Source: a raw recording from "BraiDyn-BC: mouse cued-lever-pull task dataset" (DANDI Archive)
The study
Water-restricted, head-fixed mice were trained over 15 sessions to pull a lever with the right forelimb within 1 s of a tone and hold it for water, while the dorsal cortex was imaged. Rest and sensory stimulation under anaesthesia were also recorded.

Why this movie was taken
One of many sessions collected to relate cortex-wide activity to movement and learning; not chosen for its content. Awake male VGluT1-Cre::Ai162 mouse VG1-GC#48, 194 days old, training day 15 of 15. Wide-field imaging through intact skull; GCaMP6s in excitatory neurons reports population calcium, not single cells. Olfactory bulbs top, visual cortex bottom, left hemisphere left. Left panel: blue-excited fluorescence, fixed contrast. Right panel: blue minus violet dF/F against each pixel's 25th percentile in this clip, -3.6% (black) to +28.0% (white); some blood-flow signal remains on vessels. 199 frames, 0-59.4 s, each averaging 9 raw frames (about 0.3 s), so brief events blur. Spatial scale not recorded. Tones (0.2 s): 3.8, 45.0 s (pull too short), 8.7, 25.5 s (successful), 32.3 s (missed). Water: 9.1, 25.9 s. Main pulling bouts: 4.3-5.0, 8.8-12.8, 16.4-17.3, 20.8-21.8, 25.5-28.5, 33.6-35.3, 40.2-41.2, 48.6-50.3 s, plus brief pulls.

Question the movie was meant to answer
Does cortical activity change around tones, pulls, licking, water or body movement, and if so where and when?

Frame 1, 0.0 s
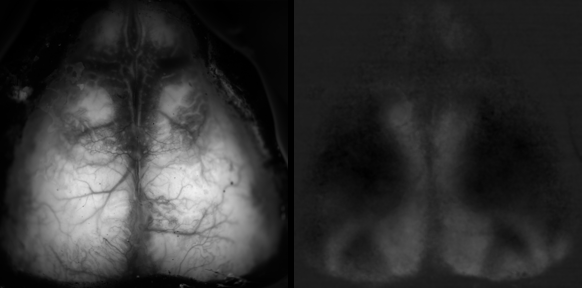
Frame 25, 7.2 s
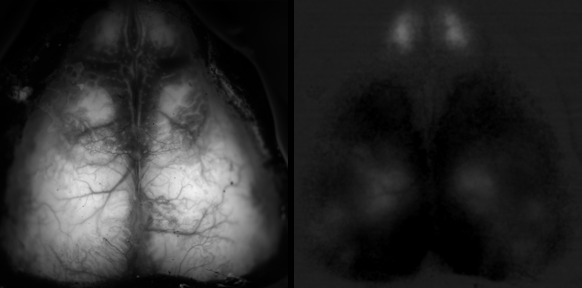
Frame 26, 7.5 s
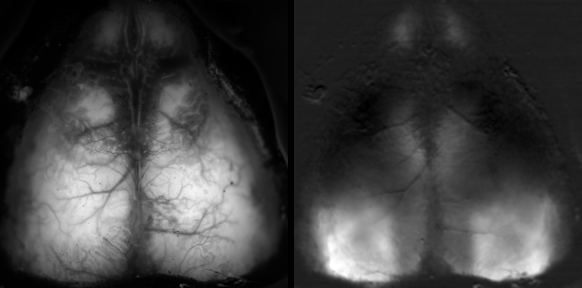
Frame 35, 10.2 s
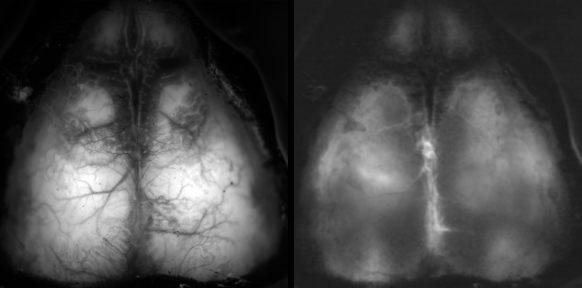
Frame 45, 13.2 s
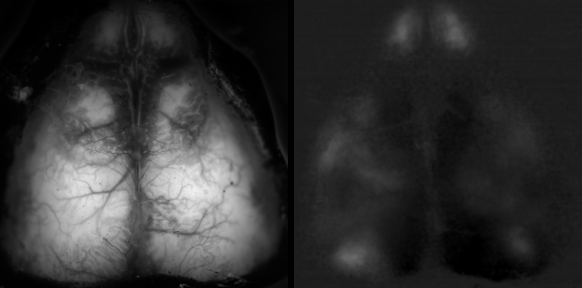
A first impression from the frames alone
Supplied behavioural events appear to run about 15.7 s late relative to the imaging. Seen in frames with the listed events: as listed, sensorimotor cortex is quiet during several pulls and strongly active when the load sensor is still (18.0-19.5 s). Moved about 15.7 s earlier, all eleven pulls from 16.4 s on fall at the start of a cortical rise, and long pulls match long activations. Earlier note calculations: load correlation goes from near 0 to about 0.9, and other recordings correlate at about 0.6-0.9 without a shift. Inference: the events and frames of this clip are misaligned, through either the source file or the preparation of this clip. A reader trusting the listed clock would wrongly find preparatory activity and silent pulls.

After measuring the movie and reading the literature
Behaviour list runs 15.7 seconds late in clip
In this one clip the listed lever pulls and body movements do not match the mouse's brain activity as timed, but moving the whole list 15.7 s earlier makes all 11 pulls that can be tested line up, so the two records were almost certainly paired with a timing error.

The deciding check, the file's camera and LED pulses or the body video, could not be run. What follows rests on the usual coupling of cortex to movement, and concerns one clip of six.

When a mouse pulls a lever, its frontal and somatosensory cortex brighten almost at once. In the five other recordings opened, two from the same animal, sensorimotor calcium follows the load sensor with a best lag between -0.3 and +0.6 s and r of 0.70-0.89. In this clip the correlation at the listed times is 0.03, 2 of 14 pulls meet a steep cortical rise, and cortex peaks at 18.4 s while the sensor is nearly still.

Sliding the behavioural list restores the usual relation. At about -15.85 s the load correlation is 0.93, a value reached by none of 3,000 phase-randomised traces or 3,000 permutations that could each choose their best lag. The pulls agree: 11 of 11 that still fall inside the movie coincide with steep rises, 9 of them within 0.15 s. When the lag was chosen on half of the pulls, the other half fitted completely at lags of -15.9 to -15.6 s, in four splits. Licks peak at -16.0 s, more weakly.

The lag does not drift: residual slope -0.002 +/- 0.003 s/s, against the 0.06 needed if a rate error had built up. Neural activity 15.7 s ahead of movement would have to copy pull onsets closely in this recording and be absent from the same mouse's other two. Published pre-movement decoding reaches a few seconds. I put misalignment at about 98%.

Some measurements were less clean. Pull-kernel correlation chose wrong lags in three control movies, the onset score is ambiguous in two controls, and image motion gave no independent clock. Load and onset tests carry the conclusion.

The cause is inferred. Averaging and baseline subtraction cannot shift time by 15.7 s; wrong excerpting could. Five normal clips make a fault in this file somewhat likelier (about 60%) than a slip in this clip's preparation. Unmatched rises predict movements, probably pulls, at about 66.1, 70.0 and 74.2 s on the clip's behaviour clock.

The source paper describes pulse-based synchronisation and illustrates it in one session; the passages read report no session-wise lag check and no misaligned session. Searches found no correction.

This is a data-quality artefact. Its use is as a warning: silent pulls, early activity or tone responses in this clip must not be read on the listed clock.

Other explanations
(a) True cortical activity about 15.7 s before movement: <0.5%. 9 of 11 onsets match within 0.15 s, and 2 of 2 other recordings of this mouse have zero lag. Published pre-movement decoding in mice is a few seconds.
(b) Chance match of two rhythmic series: <1%. 0 of 3,000 in each null; held-out pulls fit; the best mismatched pairing between movies reaches 0.68.
(c) Disengaged cortex explaining silent pulls at listed times: <1%; it does not predict the peak at -15.7 s.
(d) Clock-rate mismatch accumulated by about 258 s: about 1%. It needs about 0.06 s/s; measured -0.002 +/- 0.003.
(e) Splice inside the overlap: <1%, one lag fits its 44 s. The last 15 s of imaging and first 15.7 s of behaviour cannot be tested.
(f) Motion or blood-flow artefact: unlikely, since it would lock at zero lag. Tissue between the bulbs peaks at -16.4 s (r 0.79), but scattered fluorescence makes it non-independent; rigid image shift was too small to decide.

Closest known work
Nearest opened: PMC12307678, same dataset. Same: motor and somatosensory activity starts with the pull, which this clip shows only after the shift. Different and left as new: the offset in this clip.
PMC9671502 (opened in passages): wide-field imaging of mouse lever pulls, decodable about 3-5 s (sometimes more) beforehand; statistical and shorter, not a 15.7 s copy of the movement record.
PMC13738511 (opened, only about 2,000 characters available): mouse cortex-wide imaging with a cued lever pull; whether it uses this dataset could not be established.
PMC10199308 (seen in search only): synchronisation-pulse protocol; addresses this class of fault, not this file.
Searches for corrections or offsets found no report for this dataset.

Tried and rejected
Measurements against or not helping:
- Pull-kernel correlation gave -16.2 s here, and in controls picked wrong lags: other3 -15.0 s (r 0.66 against 0.61 at zero), other4 -24.3 s, other5 22.7 s. The other3 lag is close to this clip's, but its load peak is at +0.3 s (r 0.79) and its onset score is 13/14 at +0.1 s. Its load curve has a lesser side peak near -15 s, about 0.58 on the plot.
- The onset score is weak where rises are many or pulls few: other4 scores 6/9 near zero but 6/7 at 15.4 s, other5 2/3 near zero but 3/3 at -8.2 s. It is decisive in this clip because there are only 15 rises.
- An earlier onset measure (steepest rise in a wide window) put the 38.9 s pull 1.4 s off, because the larger rise for the 40.2 s pull fell in its window. The trace shows a separate rise for it at 23.1 s.
- Lick match is moderate (0.58). Mean dF/F after shifted brief pulls is only 1.4-2.5% for three of them, because the window begins before the rise finishes or the response is short (inference).
- Half-clip load lags of -15.65 and -16.15 s hinted at drift; onset residuals show none.
- Rigid shift has near-equal peaks at -15.2 and -9.5 s (r 0.57, 0.56), and left tissue peaks at +14.5 s (r 0.45): no independent movement clock was obtained.
- Pull durations against activation: several brief pulls contaminated by neighbours.

